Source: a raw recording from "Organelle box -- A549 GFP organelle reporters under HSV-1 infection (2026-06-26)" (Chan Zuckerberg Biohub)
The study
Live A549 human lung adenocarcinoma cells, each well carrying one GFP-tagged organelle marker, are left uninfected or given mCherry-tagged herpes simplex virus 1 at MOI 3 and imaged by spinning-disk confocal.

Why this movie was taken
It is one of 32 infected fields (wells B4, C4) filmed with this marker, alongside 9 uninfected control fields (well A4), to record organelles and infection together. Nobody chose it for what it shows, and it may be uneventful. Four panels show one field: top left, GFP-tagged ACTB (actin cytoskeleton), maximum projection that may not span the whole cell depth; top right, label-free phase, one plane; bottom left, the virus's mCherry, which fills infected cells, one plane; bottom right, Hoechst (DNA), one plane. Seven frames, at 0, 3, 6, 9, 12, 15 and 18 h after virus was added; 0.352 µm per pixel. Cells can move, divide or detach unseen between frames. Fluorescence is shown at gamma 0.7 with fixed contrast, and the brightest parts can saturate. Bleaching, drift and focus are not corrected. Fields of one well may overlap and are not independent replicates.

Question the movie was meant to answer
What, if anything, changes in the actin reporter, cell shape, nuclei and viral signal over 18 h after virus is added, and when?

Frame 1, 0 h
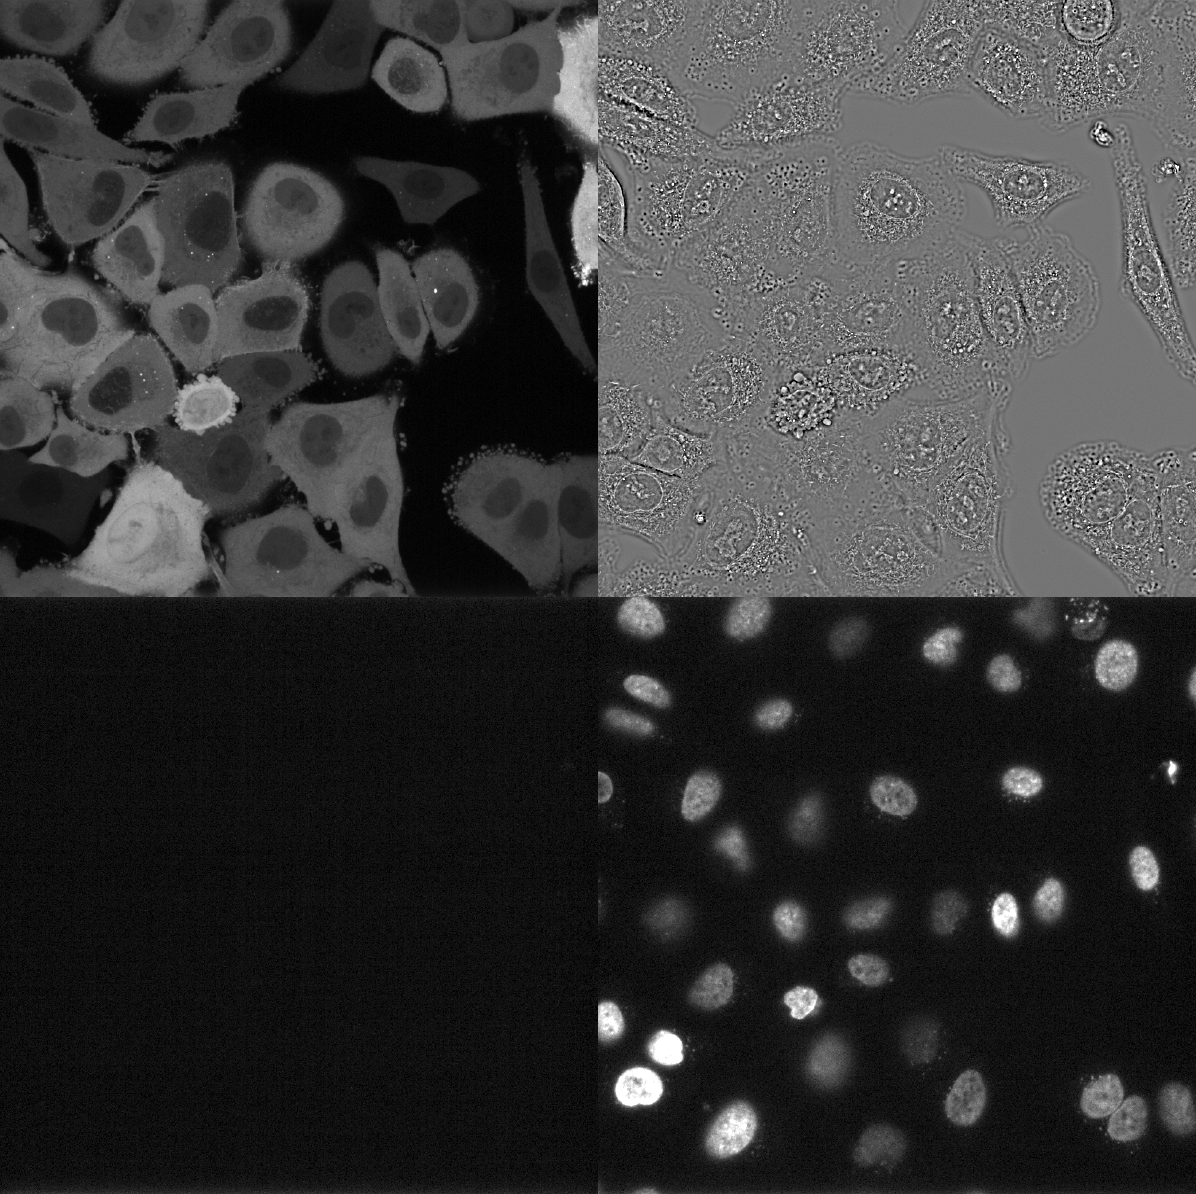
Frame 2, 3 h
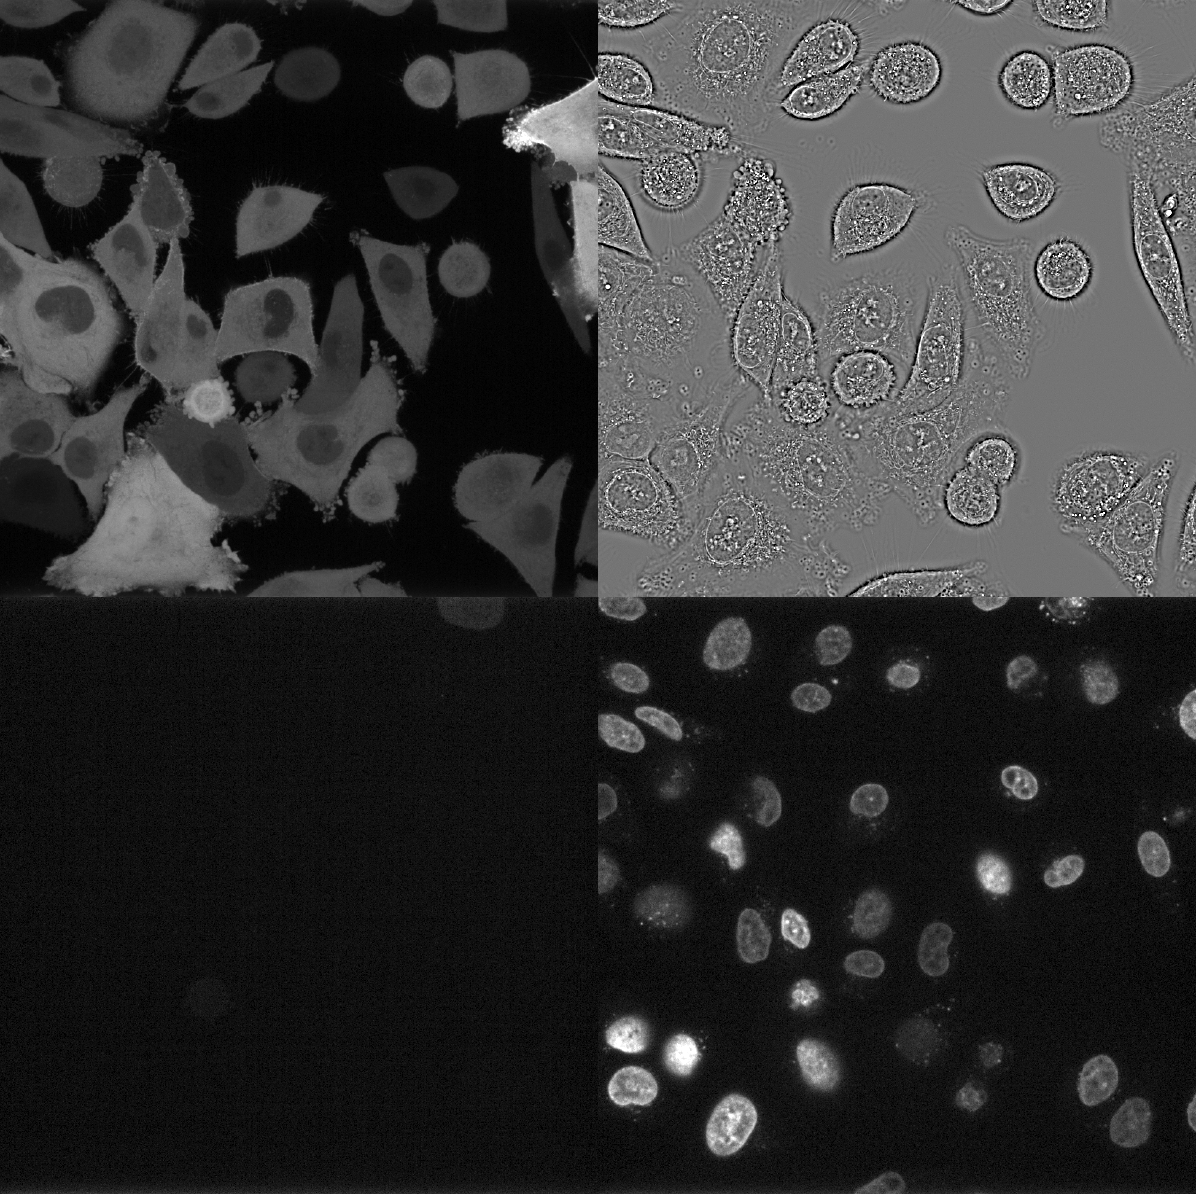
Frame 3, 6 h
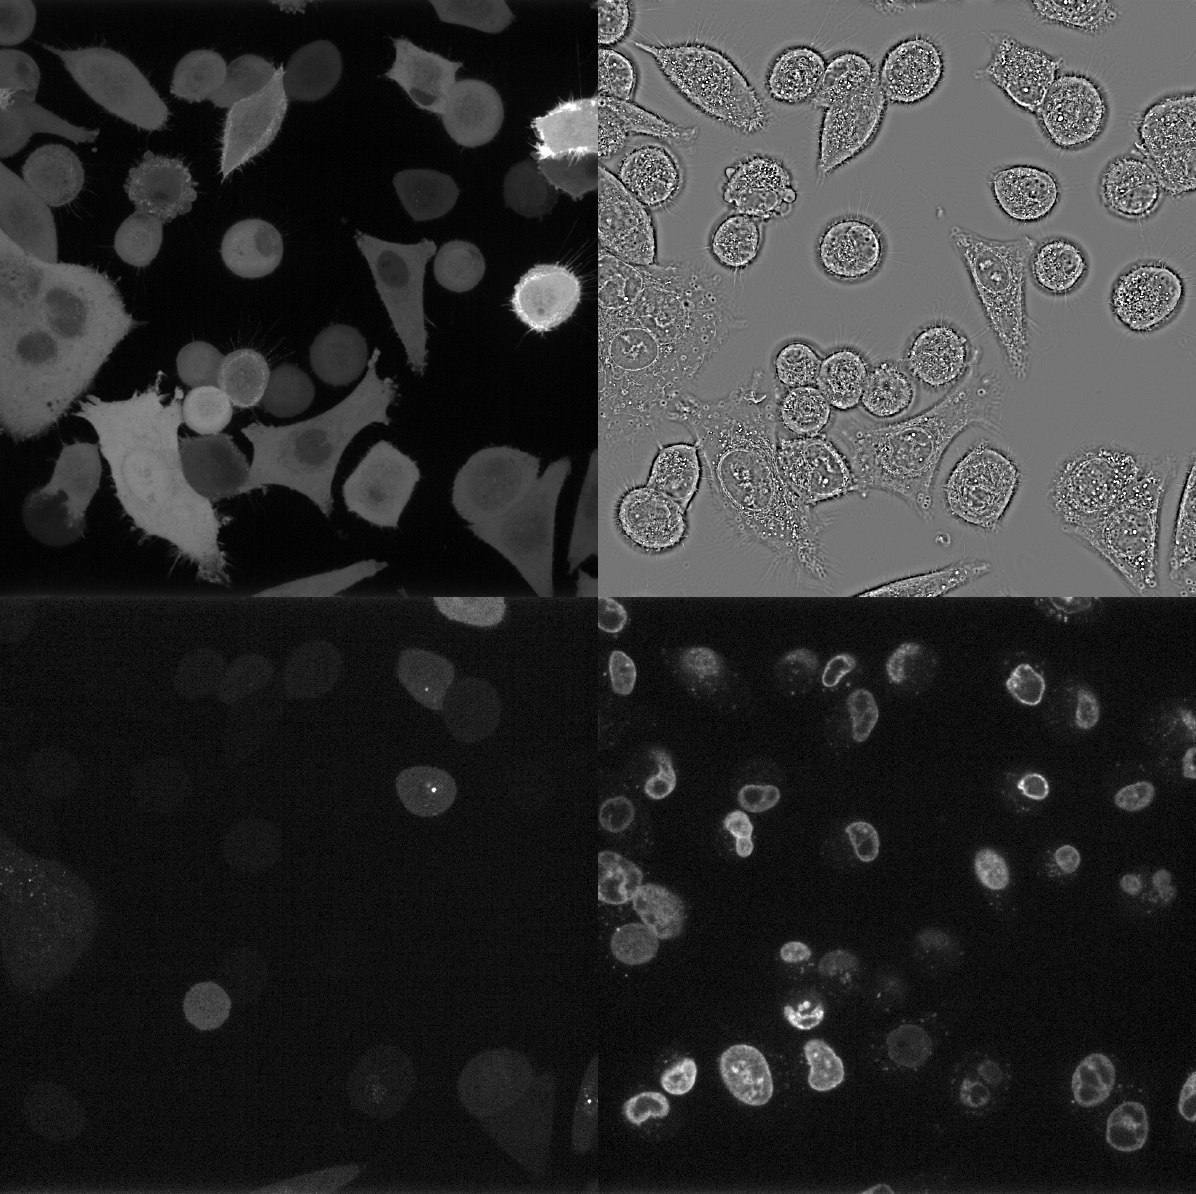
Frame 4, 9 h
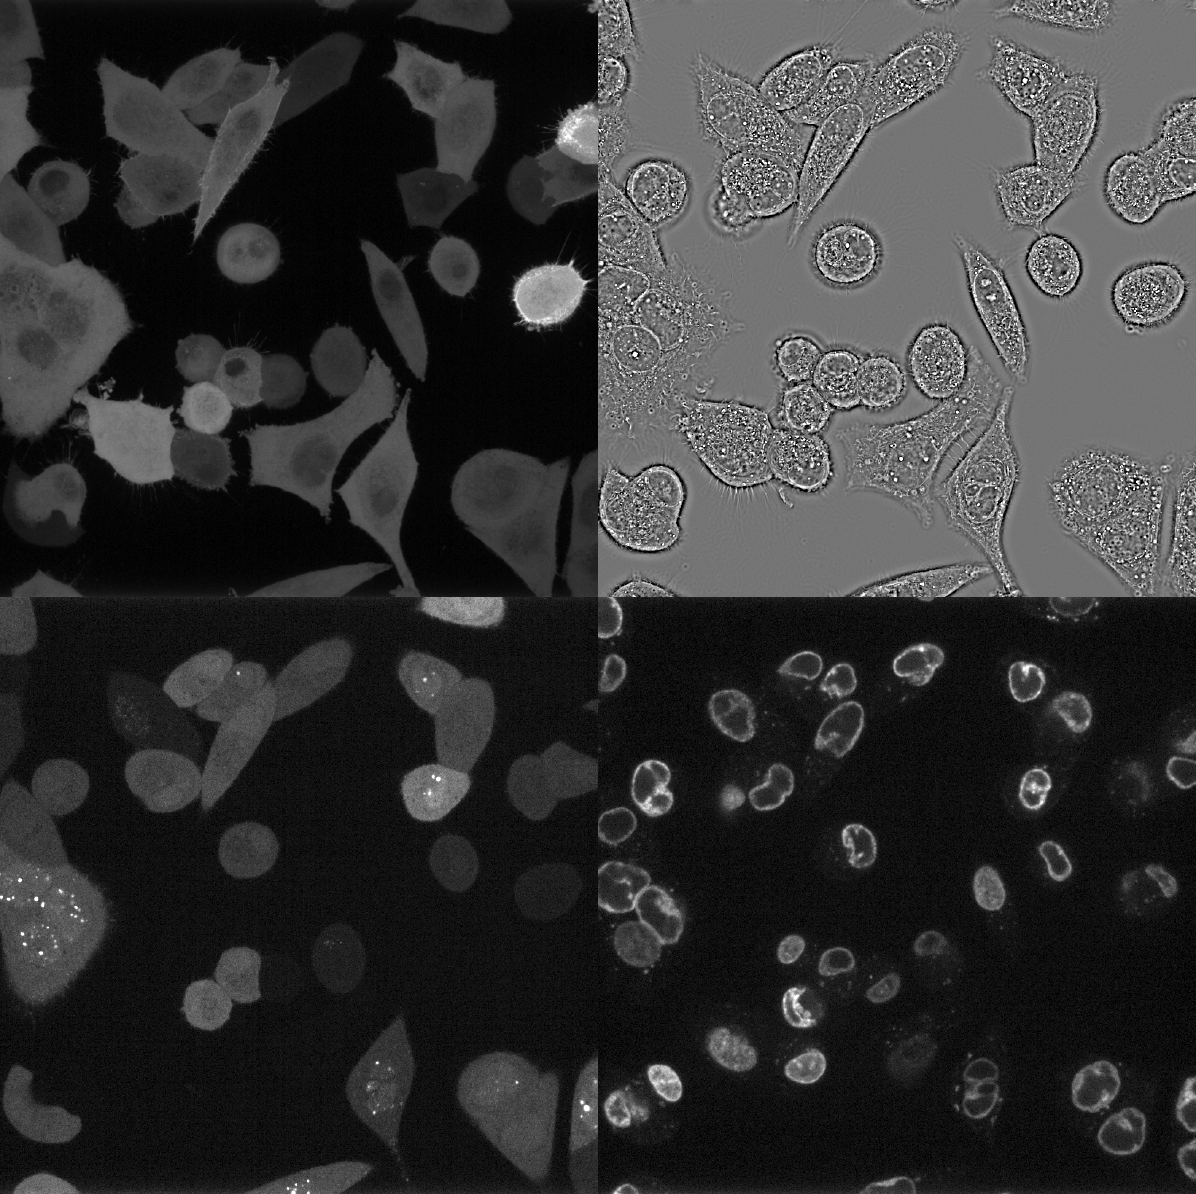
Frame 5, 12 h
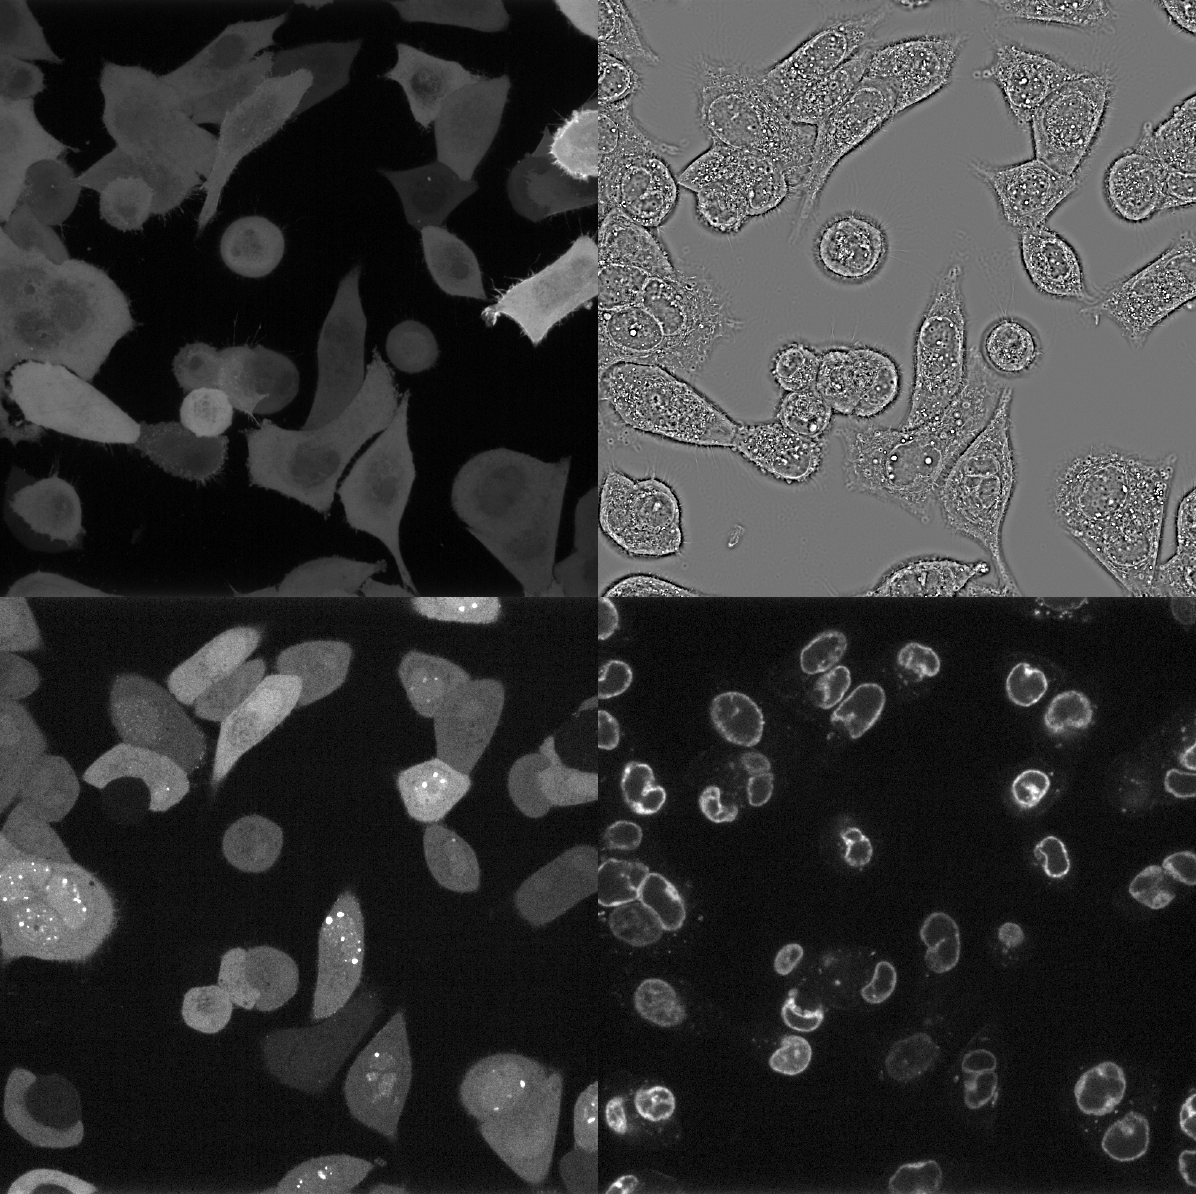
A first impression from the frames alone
Cells round before the viral reporter appears, then several re-spread while viral output climbs. Seen: cells retract by 3 h, when mCherry is almost absent, and many are spheres with retraction fibres at 6 h. From 9 to 12 h several elongate and re-attach as their mCherry rises. The notes record no such phase in uninfected fields and the same early rounding in two other infected fields. Known: HSV-1 rounding is usually described as a cytopathic effect that grows with infection, so partial recovery during high expression is the opposite order. Inference: an early, transient signal (entry, tegument or immediate-early protein, innate response, or something in the inoculum) loosens adhesion, and the cell later rebuilds it. Total cover stays below half, so recovery is local.

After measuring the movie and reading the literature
Some herpes-infected cells round up, then flatten again
In herpes-infected lung cells, many cells pull in and some become round before the viral reporter is clearly visible; of twelve round cells picked automatically at 6 hours, five flattened or stretched out again without dividing while viral output rose, three stayed round for hours, one divided and three could not be followed.

The tests that would establish cause (mock or inactivated inoculum, minute-scale tracking, blocking gene expression or contractility) cannot be run on these data. What follows is order and association.

Uninfected A549 cells spread and fill the field. In all four infected fields opened, GFP cover falls 42-47% by 6-9 h, while it rises in both controls. Nuclear counts hold steady, so cells contract rather than leave. At 3 h, with contraction under way, almost no cell has mCherry above control level.

Some cells then re-spread. Of 12 strictly round cells detected at 6 h, five flattened or elongated without dividing while mCherry rose, one divided before its products spread, three stayed round for hours, and three were lost. All five are in well C4. The clearest are the very bright right-edge cell and two dim spheres in the main field, which go from aspect ratio 1.0-1.2 to 2.0-3.3. Recovery is local: field cover regains 9-30% of its minimum, and in main and B_4_2 the gain is gone by 18 h. Several infected cells were never seen round at all.

Does each cell follow its own clock? Partly. One main-field cell is a spindle at 9 h without mCherry, a sphere at 12-15 h, and re-expands at 18 h as mCherry appears. Four of seven late-reporter cells with usable tracks behave broadly like this, two of them judged by eye; three do not. Of 15 distinct round cells first detected at 9-15 h, 12 are dimmer in mCherry than their field's median nucleus, a post hoc result also expected if rounded cells simply express less. A shock at time zero does not easily explain the late cells, but it remains possible for those round at 3 h.

'Before the reporter' is not 'before viral genes': maturation delays mCherry, its promoter is unstated, and a quarter of main-field nuclei already have rim-bright chromatin at 6 h. GFP is a maximum projection and thin edges can fall below threshold, but label-free phase shows the same spheres and spindles; GFP fading would hide recovery, not create it. The 3 h gaps leave identity inferred.

No paper accompanies the record. The nearest known case is vaccinia, which contracts cells by about 3 h 40 min and then lets them re-spread as F11 is lost. For HSV-1, a US3-dependent F-actin rise at 6 h and fall at 12 h fits; absence of volume oscillation and rounder cells late in infection pull the other way. What may be new is re-spreading in a subset of HSV-1-infected A549 cells. Mechanism is untested.

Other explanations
1) Inoculum, medium or handling shock with recovery (about 15%). For: rounding is under way by 3 h; inoculum of the control is unstated; control well starts sparser. Against: 4 of 7 late-reporter cells round only at 9-12 h. Not excluded for cells round at 3 h. 
2) Mitotic rounding (about 8% as a general account). For: 1 of 12 clearly divides (B4_4). Against: M1, M3, M5 and C4_5-A remain one cell with an interphase or rim-bright nucleus; M4's and M5's nuclei are unclear or out of focus while round, so mitosis is less well excluded there. 
3) Wrong cell identity (about 7%). For: 3 h gaps, 3 of 12 lost. Against: isolated or distinctively bright cells; mCherry order excludes a swap of M5 and M6. 
4) Projection/threshold artefact (about 3%). GFP is a maximum projection that may omit depth and thin edges fall below threshold, so areas could be biased; but label-free phase shows the same spheres and spindles. GFP fading would lower late cover, understating recovery. 
5) Passive swelling of dying cells (about 2%). Against: pointed, angular shapes and intact nuclei.

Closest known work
Nearest: PMC5425256 (opened by passage). Vaccinia in HeLa and U-2 OS: contraction peaks at about 3 h 40 min, then cells 'begin to respread' as F11 is lost. Same order; different virus and cell, with a known effector. Left as possibly new: a subset of HSV-1-infected A549 cells does the same. 
PMC6249643 (opened by passage): HSV-1-GFP in HeLa, no volume oscillation, CPE from 8-10 h; HSV sampled at 0 then 8-16 h for refractive index, so an early phase could be missed; volume is not spread area. 
PMC13431605 (opened by passage): HSV-1 F-actin +47% at 6 h, -46% at 12 h, US3-dependent; timing fits, no re-spreading in the passages read. 
PMC10374626 (opened by passage): fixed HeLa and A549; a smaller, rounder subpopulation has higher viral expression and is later in infection. This is the usual order and speaks against rounding being only early. 
PMC10385634 (opened by passage): ICP4-linked Rap1b/CDC42/RAC1 cytoskeleton change; no round-then-spread in the passages read. 
PMC5676043 (opened by passage): live HSV-1 tracking with shape features; no re-spreading in the passages read.

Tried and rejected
Isolated-component roundness undercounted because cells touch; replaced by a check. Contours that merged neighbours or shrank to the nucleus (M1 and M5; M2 at most times; M3 at 9 and 12 h; B4_4-B and B4_2-A) were not used as numbers. C4_5 cell B is cut by the frame edge and not counted. B4_4 (208,240) rejected as recovery because it divided. A uniform, population-wide recovery was rejected (cover per nucleus). A strict clock for every cell was rejected (3 of 7 late-reporter cells do not fit). Coordinates of late cells were scored by eye by one reader, unblinded. Controls A_4_4, A_4_1, A_4_8, A_4_5 not opened (limit of five).

